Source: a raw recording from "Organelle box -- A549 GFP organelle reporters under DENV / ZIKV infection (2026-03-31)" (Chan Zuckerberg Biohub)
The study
Live human A549 lung adenocarcinoma cells, each well carrying one GFP-tagged organelle marker, were imaged in 3D every 6 h on a spinning-disk confocal, uninfected or infected with Dengue or Zika virus. With this marker there are 9 Zika fields (well D6), 9 Dengue fields (C6) and 17 uninfected fields (A6, B6).

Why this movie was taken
It is one of many fields collected to compare organelles across conditions, not chosen for what it shows. This is a Zika well, D6. Left: GFP-RAB11A (recycling endosomes), a maximum projection that may not span the whole cell depth, reduced in size, gamma 0.7, brightest parts may saturate. Right: label-free phase, one plane, reconstructed from brightfield. Only 4 frames, at 0, 6, 12 and 18 h after the first; filming began a few hours after virus was added, and the dose is not given. Scale 0.352 µm per pixel. Contrast is fixed; there is no correction for bleaching, drift or focus. No channel reports which cells are infected, and cells can move, divide or detach unseen between frames. Fields of one well may overlap and are not independent replicates.

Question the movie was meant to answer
Do the RAB11A signal and the cells' number, shape or appearance in phase change over 18 h in a Zika-exposed well, and how does this compare with uninfected and Dengue wells?

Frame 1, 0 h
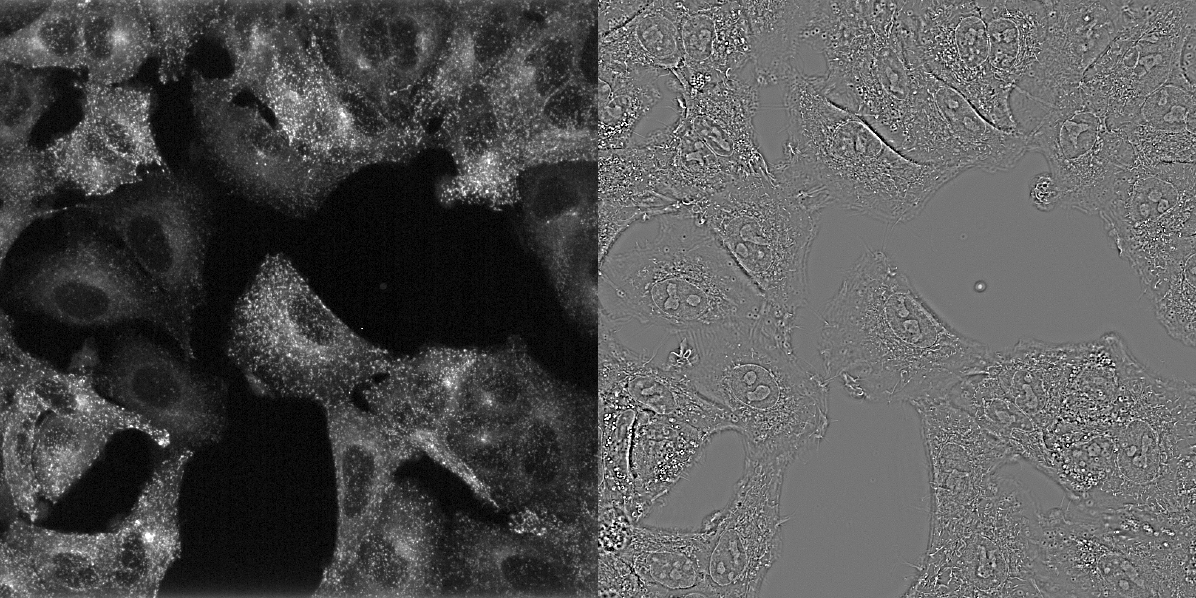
RAB11A is a small GTPase on recycling endosomes, the compartment that returns internalised receptors and membrane to the cell surface. Motors carry these vesicles along microtubules and actin between a store near the centrosome and the cell periphery, so the GFP tag reports both where the carriers sit and how much RAB11A is cytosolic. Zika enters by endocytosis, remodels the ER near the nucleus into replication sites and leaves by the secretory route. The experiment asks whether this disturbs recycling or damages the cells.

A few hours after virus addition, these A549 cells look mostly healthy: they are flat and adherent, forming sheets around open gaps, with clear nuclei and nucleoli in phase. One small, rounded granular body at a gap edge may be a dying cell or a fragment. RAB11A marks hundreds of separate puncta across the cytoplasm and out to the margins. In the central cell they crowd beside the nucleus, and several neighbours have a compact juxtanuclear focus, probably the pericentrosomal store. Other cells are dim and more diffuse, with dark nuclei. This probably reflects uneven tag expression, though cell thickness could contribute, and it cannot identify infected cells. This frame is the movie's own baseline, not an uninfected one.

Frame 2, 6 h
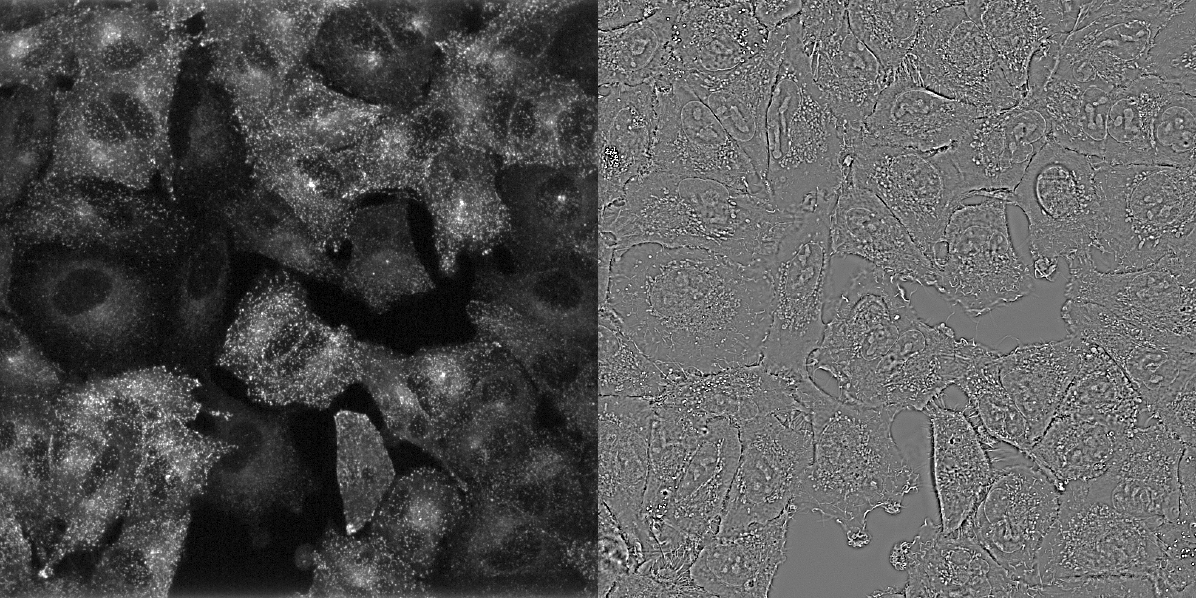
The A549 sheet keeps closing its gaps, as a migrating, growing epithelium does, with no sign of widespread cell damage. Open ground falls from about a fifth of the field to about 4%, and a dim cell now occupies part of the former large opening. Migration, spreading and division could each contribute, but cells cannot all be matched across six hours.

The central punctate cell has probably divided: two nuclear shadows now lie side by side with a line of RAB11A puncta between them, although one binucleate cell or a newly arrived neighbour would look similar. RAB11A carriers remain dispersed to the margins, and several cells show sharp juxtanuclear foci, so the pericentrosomal store and peripheral pool both persist. Bright RAB11A spots are no more numerous than at 0 h although more ground is covered, so nothing here shows carriers gathering inward.

One narrow cell beside the lower gap has a more even, less punctate signal and sharp edges; it may be contracted or stressed. Small granular bodies at gap edges could be fragments of dying cells or the tips of withdrawing processes. Thick, narrow cells and granular bodies also occur in uninfected fields, so neither points to Zika.

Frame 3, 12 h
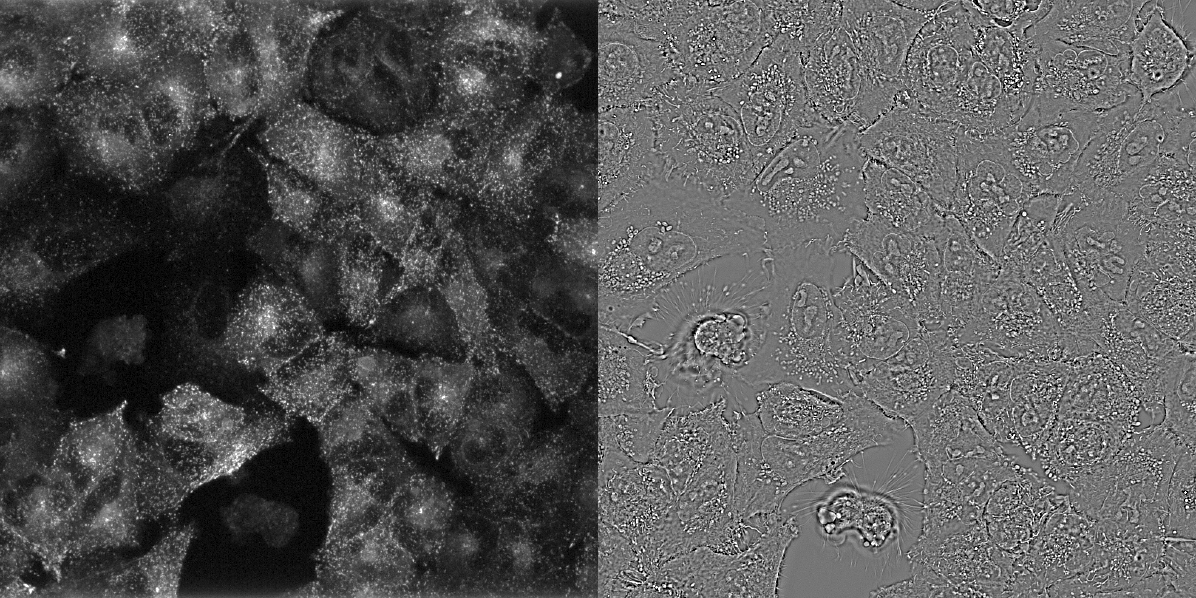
Two dim A549 cells have contracted sharply within this six-hour interval, while the rest of the sheet carried on closing ranks. The large, flat, dim cell on the left and the dim cell beside the lower gap are no longer spread, and near each place sits a lumpy, granular body, about 18 by 21 µm and 16 by 29 µm. Fine retraction fibres run from each across bare ground in phase, as if a spread cell had drawn in where it stood.

Either division or death would do this. A cell entering mitosis dismantles its focal adhesions and rounds up, leaving retraction fibres (PMC9106588), and the lower body is two-lobed, as in cytokinesis. The irregular, blebbed outlines suit apoptosis better, although dividing cells can bleb too. RAB11A is faint and even, without clear puncta, but about as bright as it was in the flat dim cells. If these are the same cells, they have not lost their labelled protein, which argues against membrane rupture.

Neighbours have filled the former large gap, and most of the open ground left is what the two cells gave up. The central pair now look like two cells with a punctate border, which supports the earlier division reading. RAB11A carriers and juxtanuclear foci persist elsewhere, so recycling compartments are not generally collapsing. Nothing here ties the two contractions to Zika.

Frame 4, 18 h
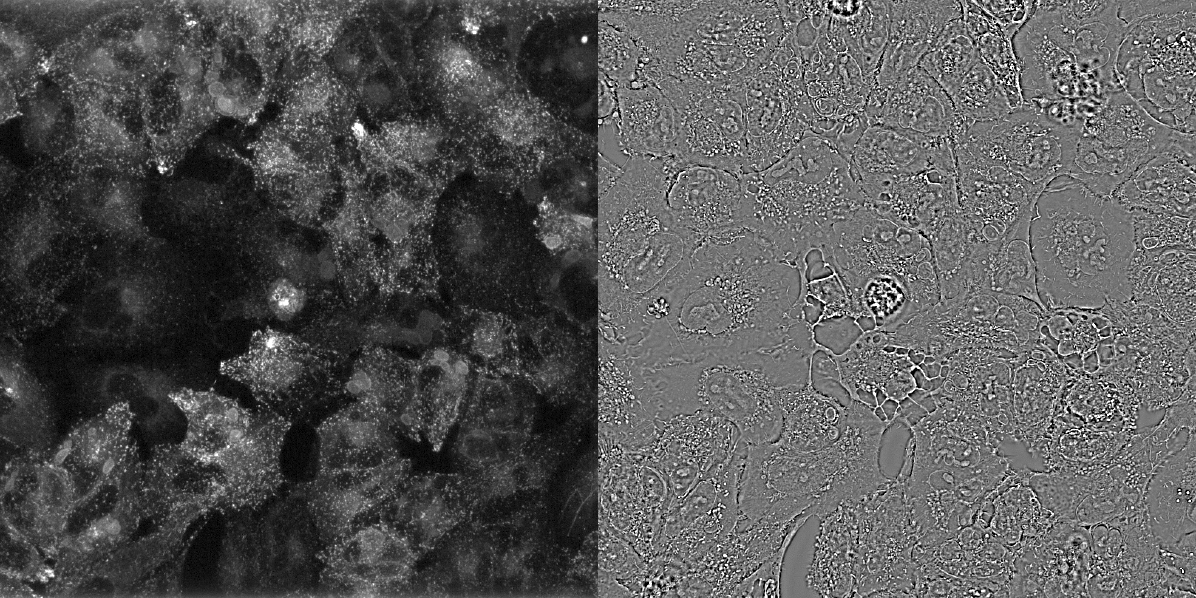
Local stress is now clear while the sheet reaches near-complete cover. Near the former central pair, a cell has drawn into a small, pointed shape, and phase shows a foam of clear, polygonal compartments with thin, straight walls around it and in a second group, where they ring a rounded cell body. They could be swollen vacuoles or spaces between retracting cells held by tethers. The contracted cells at their centres favour retraction. Zika causes ER-derived vacuolation in other infected cells (PMC6971992), but nothing here identifies the membranes.

A round, granular body about 13 µm wide beside the contracted cell holds clumped RAB11A and is probably dying, and coarse granular masses, likely dead cells or debris, lie over the sheet elsewhere.

Smooth, evenly labelled RAB11A lobes about 4 to 6 µm wide, rare at 12 h, now sit beside dark nuclear shadows in many cells. Phase shows an outline around many of them, and they are bright in bright cells and dim in dim ones, so they are probably cytosol-filled blebs or similar bounded bodies rather than nuclei. Most cells stay spread with dispersed RAB11A carriers. Fewer sharp spots sit beside nuclei and more bright clumps lie at cell margins.

The two contracted bodies are gone and flat, dim cells occupy both sites, so division and respreading, or death and replacement by neighbours, both remain possible. Infection, crowding or repeated imaging could contribute to the stress.

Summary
RAB11A marks recycling endosomes, which carry internalised membrane and receptors between a pericentrosomal store and the cell surface. At 0 h, the A549 cells were spread around open gaps, with carriers dispersed to their margins and, in some cells, gathered beside the nucleus. By 6 h they had covered most of the open ground, which fell from about a fifth of the field to about 4%, through some mix of migration, spreading and division. The central cell had probably divided. At 12 h two dim cells had contracted into lumpy bodies with retraction fibres and faint, even RAB11A. Both bodies were gone at 18 h and flat, dim cells occupied their sites, so division or death with replacement are both possible. By 18 h only about 1% of the field was open. Clear polygonal compartments had appeared in two groups of cells, a rounded granular body held clumped RAB11A, coarse granular masses lay over the sheet, and smooth labelled lobes, rare at 12 h, were common. Most cells remained spread, with dispersed carriers.

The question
The movie answers this partly. Cell cover rose throughout, so the culture was not lost, although cells were not counted. Shape and phase appearance changed locally, mostly by 18 h. RAB11A puncta persisted. Bright RAB11A spots per covered area roughly halved, mostly by 6 h, but fell by over a third in two uninfected fields too; the count cannot separate juxtanuclear foci from other bright puncta.

A limited comparison is possible with two uninfected fields (one per well), one Dengue field and two more fields of this Zika well. Open ground shrank in all of them, so closure continues with or without virus. Mean label per covered area changed by less than a fifth in each. At 18 h, smooth, rimmed RAB11A lobes were also clear in one other Zika field, and clear compartments around cells, less extensive, in both. Neither was recognised in the uninfected or Dengue fields, one uninfected and the Dengue field having cover similar to one of those Zika fields. Coarse granular masses occurred at 12 to 18 h in the Dengue and Zika fields, but uninfected fields had granular cells at 0 h. The lobes and compartments are therefore candidates for a Zika effect. One Zika well, so few fields, and no infection readout cannot establish it. Zika-driven apoptosis in A549 is usually reported around 48 h after infection or later (PMC8835863), so little death by now would not exclude infection.

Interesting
1. Smooth, rounded RAB11A lobes sit beside nuclei in many cells at 18 h. Many coincide with outlined bodies in phase, lie next to dark nuclear shadows and match their cell's brightness, so cytosol-filled blebs or similar bounded bodies are likelier than labelled nuclei. I am fairly sure they are present, less sure what they are. The 3D stacks with membrane, nuclear, ER and viral dsRNA staining would show whether they protrude and whether infected cells carry them.

2. The polygonal compartments at 18 h surround a contracted cell and a rounded cell body in a second group. They could be vacuoles or spaces between retracting cells held by tethers; tethers already spanned a narrow gap at 6 h. Their identity is uncertain. A membrane dye, ER marker and extracellular fluid tracer, imaged every few minutes, would distinguish them.

3. The two contracted bodies at 12 h may be dividing cells: cytokinesis can produce blebs, one body is two-lobed, and rounded cells with retraction fibres also occur in an uninfected field. At the left site at 18 h, one dim cell has a single obvious nucleus and a second dim cell, possibly binucleate, lies about 30 µm away. They could be daughters or neighbours that moved in. Confidence is low. Frequent imaging with a chromatin marker and a caspase or membrane-permeability dye would decide.

